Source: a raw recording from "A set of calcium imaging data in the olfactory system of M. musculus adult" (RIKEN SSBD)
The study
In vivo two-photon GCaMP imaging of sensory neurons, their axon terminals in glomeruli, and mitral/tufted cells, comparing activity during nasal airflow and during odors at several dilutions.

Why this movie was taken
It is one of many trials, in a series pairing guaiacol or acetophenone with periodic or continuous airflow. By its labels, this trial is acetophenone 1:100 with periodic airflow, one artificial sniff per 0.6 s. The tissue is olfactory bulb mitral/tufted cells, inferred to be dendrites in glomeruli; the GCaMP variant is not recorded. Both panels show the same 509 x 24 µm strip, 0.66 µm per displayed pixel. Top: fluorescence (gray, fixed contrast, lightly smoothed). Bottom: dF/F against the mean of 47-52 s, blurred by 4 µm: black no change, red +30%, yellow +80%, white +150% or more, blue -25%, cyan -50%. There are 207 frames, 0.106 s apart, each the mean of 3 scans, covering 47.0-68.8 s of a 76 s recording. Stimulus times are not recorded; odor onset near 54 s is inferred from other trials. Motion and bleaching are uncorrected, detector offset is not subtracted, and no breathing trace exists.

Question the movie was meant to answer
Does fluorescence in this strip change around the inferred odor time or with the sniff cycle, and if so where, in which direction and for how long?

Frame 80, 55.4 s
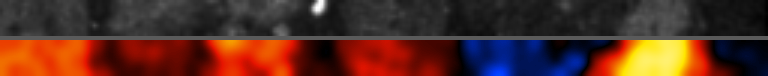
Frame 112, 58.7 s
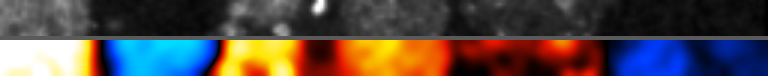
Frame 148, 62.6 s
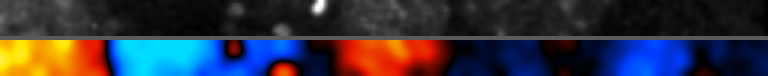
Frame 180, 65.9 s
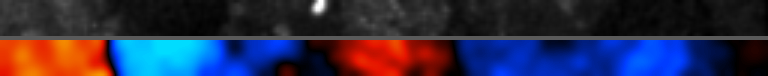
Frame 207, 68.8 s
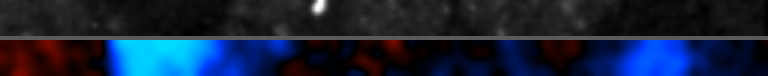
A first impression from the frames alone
The glomerulus with the largest airflow swing loses its rhythm after odor onset and stays silent about 8 s after the odor response collapses. Seen: the first domain cycled between about -28% and +27% before odor. It drops below its mean from about 55.5 s, deepens over roughly 2-3 s to -42 to -47%, loses its 0.6 s rhythm and is still about -43% at 68.8 s, while its neighbors follow each sniff. Inference: the level lies below its pre-odor troughs, so airflow had also sustained a standing calcium level that did not clear between sniffs, and odor removes both parts. Loss of receptor input through adaptation or presynaptic inhibition would abolish the rhythm simply; lateral inhibition would have to outlast the strong excitation of its neighbors. The duration is well supported, the cause is not.

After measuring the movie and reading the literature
Odor briefly excites, then silences, an airflow-driven glomerulus
A cluster of nerve endings in a mouse's smell center that pulsed with every puff of air was briefly excited by one odor, then went dark and lost its pulse until the recording excerpt ended about eight seconds after the main odor response.

The cause of this effect could not be tested: no movie opened here shows receptor terminals, drugs, blank odor or one odor at several doses. The effect itself is clear, in 2 of 2 periodic acetophenone trials of apparently one field.

The glomerulus that follows artificial sniffs most strongly, cycling between about -29% and +28%, darkens to about -45% once odor arrives. Its rhythm falls from 60 units to 0.2 by 59.7 s. It stays below every pre-odor value from 56.7 s to the end. A faint late rhythm is nearly opposite in phase to the original and follows the neighbors, so it is not recovery. Movement, clipping and averaging do not explain the loss: tissue shifts are below half a pixel, almost no pixels are black-clipped and both display panels lose the rhythm.

The reader missed that odor excites this glomerulus first. Under periodic flow this hides within a sniff. Under continuous flow, in one trial, fluorescence jumps from 57 to 193 and then decays to nearly the same floor. A second glomerulus shows a larger transient, collapse and lost rhythm in the same two periodic trials. Guaiacol also excites the first one, and leaves its rhythm at about 40% afterwards in 2 of 2 periodic trials.

Excitation alone is not enough, however. Two neighbors are excited more, keep pulsing through the odor and have a fourfold larger rhythm afterwards. Only 2 of 4 clearly excited domains fall silent: those whose odor response itself collapses.

My explanation, at about 55%, is that receptor neurons of these two glomeruli adapt or are silenced by over-depolarization. Airflow is sensed through the same pathway, so both signals would go together. Lateral inhibition is less likely, because glomeruli suppressed without visible excitation regain rhythm by about odor end, but strong inhibition of sensitive glomeruli is not excluded.

Two claims are trimmed. The silence may not be odor-free: two neighbors remain active, although their late rhythm is in antiphase to their odor response, so residual odor is not proven. And the standing calcium that odor removes also exists under continuous flow, at the level of sniff troughs, so it need not be carried over between sniffs.

The nearest paper I opened, PMC7198493, shows such silencing by odor and mechanical puffs in mutant receptor neurons in slices. What remains new is the sequence in vivo at mitral/tufted dendrites, in two domains. The probable source paper could not be read, and its Figure 8 may plot this trial. I rate it a new case of a known kind.

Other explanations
1. Lateral or feed-forward bulbar inhibition (20%). For: G, without visible excitation, falls from 4.3 to 0.9 in acetophenone, and A and E lose about half in guaiacol. Against: in those the rhythm is back by about odor end, unlike B, and B is excited first. Stronger inhibition of sensitive glomeruli, as PMC11908152 proposes, is not excluded.
2. Presynaptic inhibition or transmitter depletion within the glomerulus (18%). For: follows B's own excitation. Against: usually recovers in about a second (established knowledge); PMC4585128 finds nerve-evoked drive intact in habituation. Needs terminal imaging.
3. Residual odor prolongs the silence (about 50% as a contributor, not exclusive). For: A and D stay active after 62 s in 2 of 2 periodic trials; in 34 A's level is nearly back at baseline while B recovers (+0.10 at the end). Against: the late rhythm of A is about 175 degrees from both its odor phase and its pre-odor phase, so it is not simply the same odor sniff continuing. Odor arriving between air pulses, or a rebound, are both possible.
4. Inverse agonism by acetophenone (3%): excitation comes first.
5. Focus, motion, bleaching, clipping or averaging (under 2%): see details.
6. Valve or flow change (under 2%): guaiacol trials keep B's rhythm, and E and G keep their phase. No blank trial.

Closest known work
NEAREST OPENED: PMC7198493 (passages). Receptor neurons lacking OMP fire, then fall silent below basal firing under repeated odor (a mix including acetophenone) or mechanical puffs; firing is suppressed about 4.7 s after a puff. Same: excitation then silence, with airflow and odor sharing the cascade. Differs: knockout or drug-treated cells in slices; cells with normal OMP kept firing. LEFT AS NEW: the sequence seen in vivo in mitral/tufted dendrites of 2 domains, with sniff-by-sniff loss of the airflow signal.
PMC4585128 (passages): 30 s of odor lowers later odor responses for minutes, from the periphery. Differs: odor responses, not airflow rhythm or below-baseline level. It cites Lecoq 2009 for fast peripheral adaptation at high concentration.
Lecoq 2009, PMC6666444: not available, known only through citations.
PMC11908152 (passages): mitral/tufted glomeruli with sensitive input respond less at high concentration, attributed to inhibition rather than rapid adaptation; no airflow rhythm.
PMC13116878 (passages): glomeruli have airflow-influenced basal activity, which lets odors cause decreases; no sniff-resolved loss.
PMC6597857 (passages): inhalation-linked suppression in single mitral/tufted cells, and incomplete odor clearance.
PMC7335155 (passages): odor antagonism in receptor neurons; weaker match.

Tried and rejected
Focus or motion: registration, puncta, even darkening. Bleaching: recovery in 34, full rhythm in 36. Black-level or colour-scale clipping: zero-pixel count and both panels. Valve artefact: guaiacol trials and unshifted phase of E and G. Pure lateral inhibition: compared with G, A and E. 'Rhythm loss scales with direct excitation': rejected by A and D. Late return of B as recovery: rejected by phase. Gray-panel dF/F (-0.8) exaggerates depth, so the colour panel was used. Not testable: source Figure 8/S8, receptor terminals, blank odor, dose.

